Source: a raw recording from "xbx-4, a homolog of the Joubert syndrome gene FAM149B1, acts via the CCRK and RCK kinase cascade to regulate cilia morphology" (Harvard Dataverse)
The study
The authors study XBX-4, the worm homolog of the Joubert syndrome protein FAM149B1, in sensory cilia. They filmed GFP-tagged XBX-4 in AWA, amphid and phasmid cilia of live wild-type and dyf-18 mutant worms (DYF-18 is the worm CCRK kinase), to make kymographs and measure particle velocities. All recordings were deposited, including those filed as not moving or discarded, so movement should not be assumed.

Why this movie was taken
It is one of the wild-type AWA recordings. It shows the head at the cilia of the AWA olfactory neuron. Grey is XBX-4::GFP, expressed from a gpa-4-derived AWA promoter (promoter and tag order inferred from the file name); dendrites and autofluorescence may also appear. One channel (488 nm), one focal plane, 252 frames 0.301 s apart, 0 to 75.5 s; 512 x 512 px, 0.133 µm per pixel. No stimulus is recorded; age, immobilisation and orientation are unknown. Frames are lightly smoothed, with fixed contrast (gamma 0.5; bright spots may clip) and no bleach correction. The stack was probably motion-aligned, so shifting black borders and whole-image jumps or rotations can be artefacts.

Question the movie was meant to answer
Where is XBX-4::GFP in wild-type AWA cilia, and does any of it move along them, in which direction and how fast?

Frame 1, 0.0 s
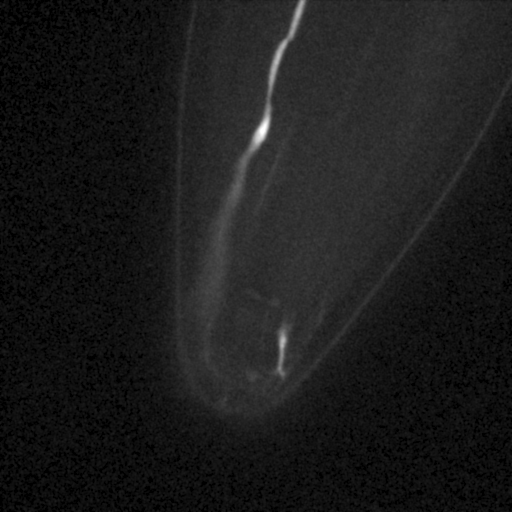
The AWA olfactory neurons are a left-right pair, each sending a dendrite to the nose that ends in a cilium. In other work, the AWA cilium springs from one transition zone, has a short stalk and then breaks into a tree of branches enclosed by sheath glia [PMC3965213]. Intraflagellar transport (IFT) builds such cilia: kinesin-2 motors carry cargo toward the tips and dynein returns it, typically at about 0.5 to 1.5 µm/s. In AWA, IFT is seen almost only in the stalk [PMC11593760]. XBX-4 is studied alongside the ciliary kinase DYF-18, so the recording asks whether XBX-4 rides this transport, stays in place or diffuses.

At the start, XBX-4::GFP fills a long dendrite-like process, with a swelling about 37 µm behind the nose. That is too far back for the ciliary base, so this is probably a dendritic varicosity. Beyond it, the process broadens and dims, probably by leaving the focal plane.

Near the nose tip, XBX-4::GFP also labels a short process about 7 µm long: a soft rear end, a bright bulb, a thin shaft of about 3 µm and a small fork. This fits an AWA ending, probably the partner neuron's, with the bulb as ciliary base and the shaft as stalk. XBX-4 is therefore not restricted to cilia; one frame cannot show transport.

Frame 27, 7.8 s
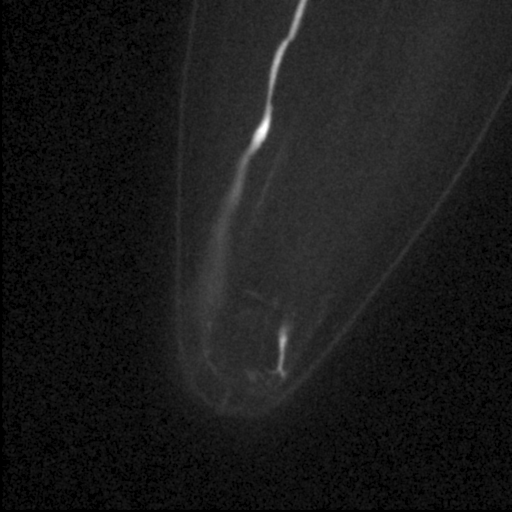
XBX-4 holds a steady distribution over these 8 s. The dendritic swelling keeps its place and shape, which fits a fixed varicosity with a larger volume of labelled protein rather than a cargo packet, since a packet at typical IFT speed would have moved about 4 to 12 µm.

The candidate cilium likewise keeps its bright bulb and dimmer shaft, apart from a loss of about a tenth of the bulb's brightness, more likely bleaching or focus than export. A base-heavy pattern fits the periciliary compartment, a bulge at the foot of worm cilia [PMC3965213], and could come from its greater thickness, from protein held there, or from balanced traffic in and out. No discrete particle stands out along the shaft in this interval, although a faint one could cross its 3 µm in only 2 to 6 s.

Fine threads around the nose, a small patch just ahead of the fading dendrite and the fork's side arm are all present at both ends of the interval, so no branch grows or retracts. They could be thin AWA ciliary branches carrying a little XBX-4, or autofluorescent nose structures.

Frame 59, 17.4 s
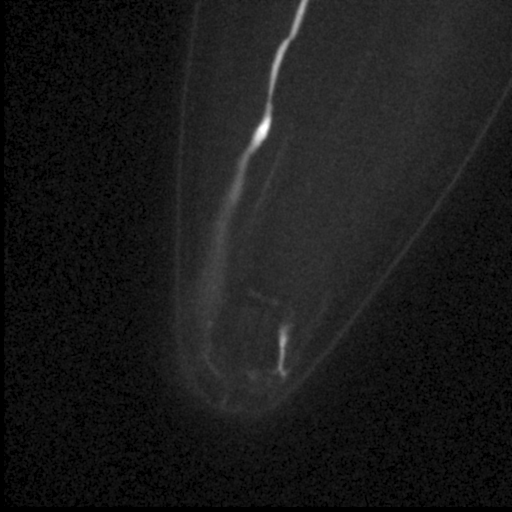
XBX-4 stays in the same compartments through this interval, but faint material now seems to travel within the candidate cilium. Two weak ridges, only about 10% brighter than the local shaft, advance from the bulb side toward the fork at roughly 0.7 to 0.8 µm/s, near 9 to 11 s and 13 to 15 s. Each is too weak to be certain alone, but that speed and direction are what kinesin-2-driven IFT would give. No matching movement is seen back toward the bulb.

The dendritic swelling remains fixed and no packet leaves it, which supports a stable varicosity. The bulb stays brighter than the shaft, so any traffic runs over a large pool that does not move.

A thin, curved thread persists just ahead of where the long dendrite fades and reaches toward the nose, with a small fixed patch between them. It could be that dendrite's own cilium, with the brighter short process belonging to the partner AWA, but the junction is too blurred to confirm continuity and autofluorescence remains possible.

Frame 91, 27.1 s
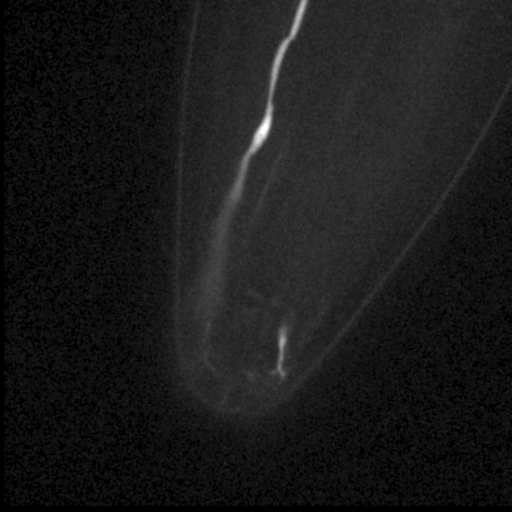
The candidate cilium keeps its base-heavy XBX-4 pattern while faint material again appears to move toward the fork. A weak ridge crosses most of the shaft between about 19.6 and 22.9 s at roughly 0.7 µm/s, and brightness changes along the shaft over this interval reach the fork side about a second after the bulb side, with no sign of the reverse order. This favours anterograde transport over diffusion, which would spread both ways, although the single ridge is close to the noise.

The dendritic varicosity has now held its place for 27 s, and no bright packet leaves it or travels along the dendrite. The dendrite looks crisper for about 9 µm ahead of the swelling, but this whole length brightens together within about a second near 25 s, so a small tilt or focus change explains it better than XBX-4 spreading forward.

The fork carries label in both arms, showing that XBX-4 reaches the front of the shaft rather than staying near the base. Its arms have been present all along, so this is not new branching.

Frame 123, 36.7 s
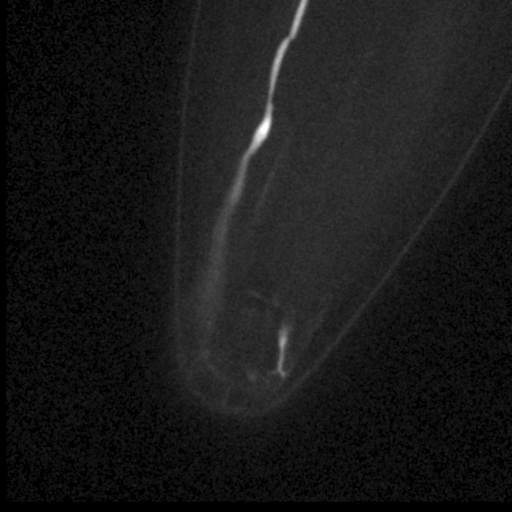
XBX-4 moves along the candidate cilium. From about 28 to 31 s a faint particle, roughly 10% brighter than the shaft around it, leaves the bulb side and runs about 2.5 to 3 µm to the fork at about 0.7 to 0.8 µm/s. Its single direction and steady pace fit XBX-4 riding anterograde IFT, probably driven by kinesin-2; diffusion would not carry a compact spot one way, and head motion would shift the whole process at once. The motor itself is not labelled. In other work, IFT-B movement in AWA is likewise seen mainly in this stalk [PMC11593760]. No return track is seen, although one fainter than about a tenth of the shaft's brightness could be missed.

Most XBX-4 does not join this traffic. The bulb remains the brightest part, so its pool is probably retained there or simply occupies a thicker compartment, and the moving fraction adds only a little to the shaft at any moment.

The dendritic varicosity stays fixed and sends out no visible packet. The fork and nose threads keep their places, with no branch loss or growth.

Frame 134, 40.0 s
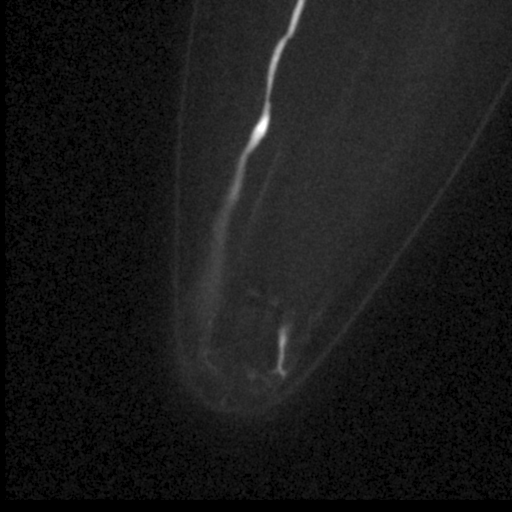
XBX-4 keeps the same distribution in both AWA processes, and no further particle is seen leaving the bulb in these 3.3 s. A crossing of the 3 µm shaft at the pace seen earlier would take about 4 s, so a short gap says little; it means only that clear particles are not continuous.

The varicosity shifts toward its neighbouring cuticle by about 0.4 µm, but the cuticle moves almost as far at the same moment while the nose ending stays put, so the head tilted or the alignment pivoted slightly; XBX-4 was not carried along the dendrite. The bulb dims by about 10% during the same tilt and the shaft hardly changes, as expected if the bulb slips a little out of focus.

The curved thread ahead of the fading dendrite lies in line with it, modestly favouring that dendrite's own distal ending or cilium over an unrelated nose structure.

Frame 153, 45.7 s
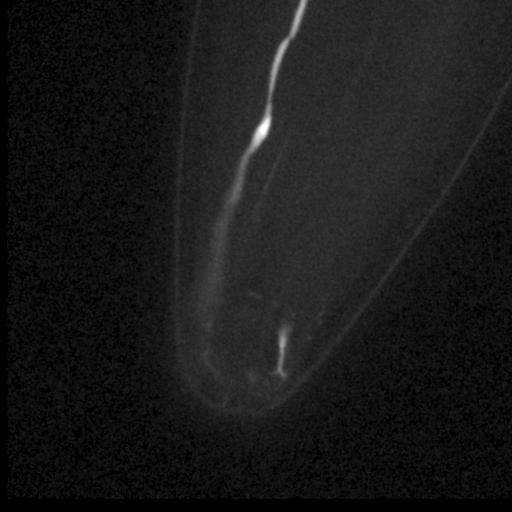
A second, brighter XBX-4 particle enters the shaft of the candidate cilium. It separates from the front of the bulb at about 44 s, lingers just ahead of it for roughly a second, and by 45.7 s sits about half a micrometre into the shaft, up to about 20% brighter than its surroundings. The bright bulb itself stays where it was, so this is a small portion leaving a large stationary pool. The slow start could reflect passage through the transition zone: in other worm chemosensory cilia, kinesin-II moves at only about 0.1 to 0.35 µm/s there before speeding up [PMC11043347]. No transition-zone marker is present, so this is a guess.

The ending's anatomy fits that reading: a soft rear end about twice as wide as the shaft leads into the bulb, then the thin shaft and the fork, as a dendrite would lead into a periciliary compartment and a ciliary stalk.

The varicosity moves about 0.3 µm back, away from its neighbouring cuticle, with the dendrite and cuticle together while the nose hardly moves. This undoes the earlier tilt, so XBX-4 was not transported along the dendrite. The small patch between the dendrite and the curved thread stays in place.

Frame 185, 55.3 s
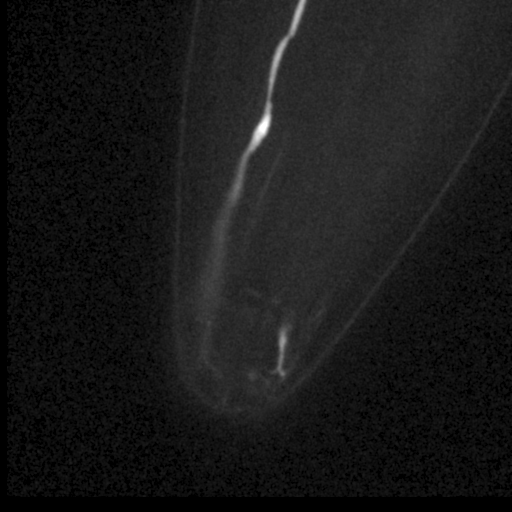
The XBX-4 particle that left the bulb now runs the length of the shaft. It advances from just ahead of the bulb at 45.7 s to near the fork by about 48 s, at roughly 0.7 to 0.9 µm/s, once it is clear of the base. This is the clearest transport event so far: one compact spot, moving one way on a cilium that holds still, at a speed within the range of kinesin-2-driven IFT. It cannot be traced into either fork arm, either because it becomes too faint there or because the XBX-4 unloads or spreads among branches. In other work, IFT is only very rarely seen in AWA's thin branches [PMC11593760]. No spot is seen returning.

The bulb's bright pool stays put throughout, so it is retained or simply thicker, while a minor fraction travels. Its brightness wavers by some 10 to 20% with the small focus changes, without a matching gain in the shaft.

The dendritic varicosity keeps its place and shape, and no packet leaves it. The fine line from the fixed patch into the curved thread remains a plausible, much dimmer ending of that dendrite; its course does not change.

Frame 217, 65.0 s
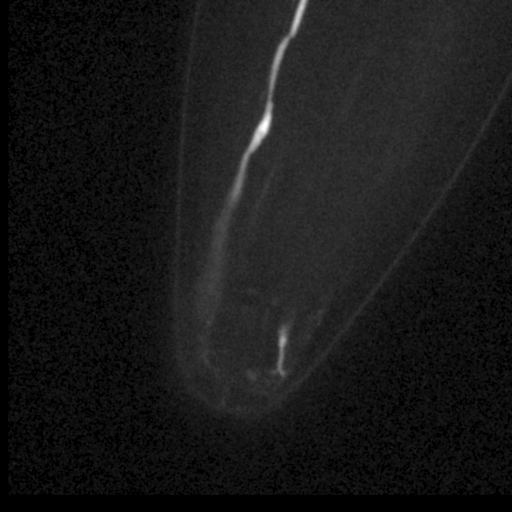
XBX-4 keeps its base-heavy pattern in the candidate cilium, and transport is less evident than in the interval before. No strong particle crosses the shaft in the first nine seconds, though brightness changes still tend to pass from bulb to fork, hinting at fainter anterograde traffic. At the very end, from about 64.7 s, another weak particle starts along the rear of the shaft toward the fork. Clear particles are therefore well separated in time, about 17 s between the last two, with perhaps dimmer ones between them.

The bulb stays in place, as before, and its soft rear end keeps the same width. It could be a flared periciliary compartment or the partner neuron's dendrite leaving the focal plane and blurring, as the long dendrite does. The second would also help explain why no dendrite is seen joining this cilium.

The varicosity, now fixed for 65 s apart from small head tilts, still releases no visible packet. The dendrite just ahead of it brightens by about a third as the dendrite behind it dims, as a tilt through the focal plane would produce.

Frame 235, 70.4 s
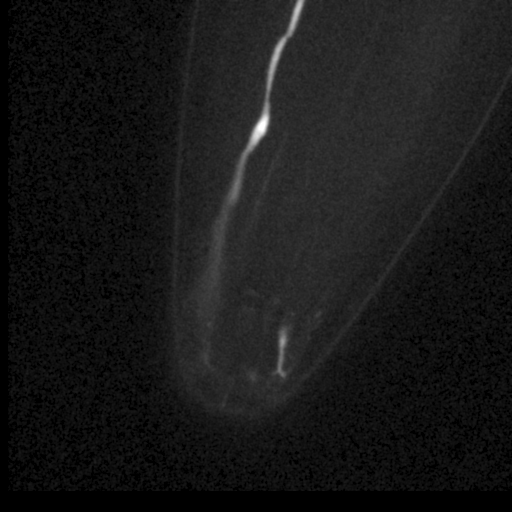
The weak XBX-4 particle that started near 65 s completes a run along the shaft, reaching the fork by about 68 s at roughly 0.7 to 0.9 µm/s. It is the third clear movement and matches the others in place, direction and speed, which strengthens the case that a minor fraction of XBX-4 rides anterograde IFT along this stalk. Again no spot is seen returning, so XBX-4 may come back in forms too faint or dispersed to detect, or by diffusion.

The varicosity moves about 0.3 µm toward its neighbouring cuticle, but the whole visible dendrite swings with it and the cuticle follows to a lesser extent, while the nose ending barely moves. This repeats the tilt seen at 40.0 s, so XBX-4 was not transported along the dendrite. The swelling looks slightly brighter, yet no packet enters or leaves it; a small change in focus explains this better than XBX-4 accumulating there.

The bulb dims late in the interval while its position and the fork are unchanged, as expected if the tilt carries it slightly out of focus. That loss is not matched by a gain farther along the cilium.

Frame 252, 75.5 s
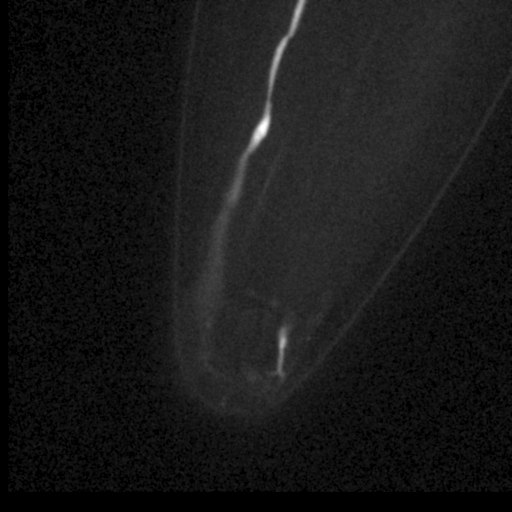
XBX-4 ends the recording in the same compartments, with no clear new particle in these last 5 s. The bulb dims a little further, then brightens by about 40% in roughly a second near 72 s. Delivery of protein is an unlikely cause, because the dendrite ahead of the varicosity loses about a quarter of its signal at the same moment: the focal plane shifted. The varicosity drifts back about 0.2 µm with the dendrite around it, again slight head movement or alignment. The fork arms and nose threads remain, so no branch grows or is lost.

Over 75 s, XBX-4 is seen in both dendrite and probable cilium, with most of it in stationary pools. A minor fraction moves along the 3 µm shaft: three particles, starting near 28, 44 and 65 s, each went from the bulb toward the fork at about 0.7 to 0.9 µm/s, with fainter candidates earlier. That fits anterograde IFT. No return movement was found, and nothing travels visibly along the dendrite. Most XBX-4 probably stays at the base by retention or because that compartment is thicker.

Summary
The AWA neurons hold most of their XBX-4::GFP in stationary pools for the whole 75.5 s, while a small fraction travels along the probable cilium toward its tip. XBX-4 fills a long dendrite with a swelling about 37 µm behind the nose. It also fills a separate 7 µm ending near the nose tip, probably the partner AWA's: a soft rear end, a bright bulb, a thin shaft of about 3 µm and a fork. In other work, AWA has a single cilium with a short stalk that breaks into branches [PMC3965213], and IFT is seen almost only in the stalk [PMC11593760], so the bulb is probably the ciliary base and the shaft the stalk.

Three XBX-4 particles run from the bulb side to the fork, at about 28 to 31 s, 44 to 48 s and 65 to 68 s, each only about 10 to 20% brighter than the shaft. Fainter candidates appear near 9, 13 and 20 s.

The swelling stays at a fixed point on the dendrite and releases no visible packet, so it is probably a varicosity. Its 0.3 to 0.4 µm displacements, at 40.0, 45.7 and 70.4 s, accompany shifts of the dendrite and cuticle, as expected from head tilt or alignment. A sudden brightening of the bulb near 72 s coincides with dimming of the dendrite and is a focus shift. The shaft loses about a fifth of its signal over the recording, probably to bleaching and focus.

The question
The movie answers most of the question. XBX-4::GFP occupies the dendrite and the probable cilium, out to its fork and richest in the bulb. Without a ciliary marker, that ending and its base are identified only by shape and position.

Some XBX-4 does move, and the direction is anterograde, from bulb to fork. The three clear particles give about 0.7 to 0.9 µm/s, and brightness changes along the shaft as a whole pass forward at about 0.8 to 0.9 µm/s. The same analysis finds no directed movement along the dendrite or in tissue beside the cilium. No retrograde particle was found; one at least 15% brighter than the shaft should have been seen, but fainter return traffic remains possible. Three particles from one cilium are too few for a reliable mean speed or frequency. The speed fits kinesin-2-driven IFT, but no motor is labelled here.

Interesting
1. XBX-4 moves visibly only forward. It could ride anterograde IFT trains and return dispersed, by diffusion, or in amounts too small to see. The forward movement is clear; the fate at the fork is a guess. Filming XBX-4 together with an IFT-B protein, in wild type and in worms with temperature-sensitive kinesin-2 mutations, would show whether it rides trains, and brighter, faster imaging would test for return.

2. The bulb keeps a large fixed XBX-4 pool while small portions leave it. This could reflect retention at the base, a loading site for transport, or simply a thicker compartment. The particle that left at about 44 s lingered just ahead of the bulb before speeding up, which could be passage through the transition zone. A volume marker and a transition-zone marker, followed by FRAP of the bulb and shaft, would separate these; dyf-18 mutants would show whether the kinase affects retention or release.

3. The dendrite carries abundant XBX-4 well behind the cilium, with a varicosity that persists for 75.5 s. XBX-4 could have a cytoplasmic role or reserve there, or transgene overexpression could cause spillover; the swelling could be a thicker stretch, a collecting site, or strain from mounting. The presence is clear, but its meaning is uncertain. GFP inserted at the endogenous xbx-4 locus, limited to AWA by split GFP, with a cytosolic marker, would test this.

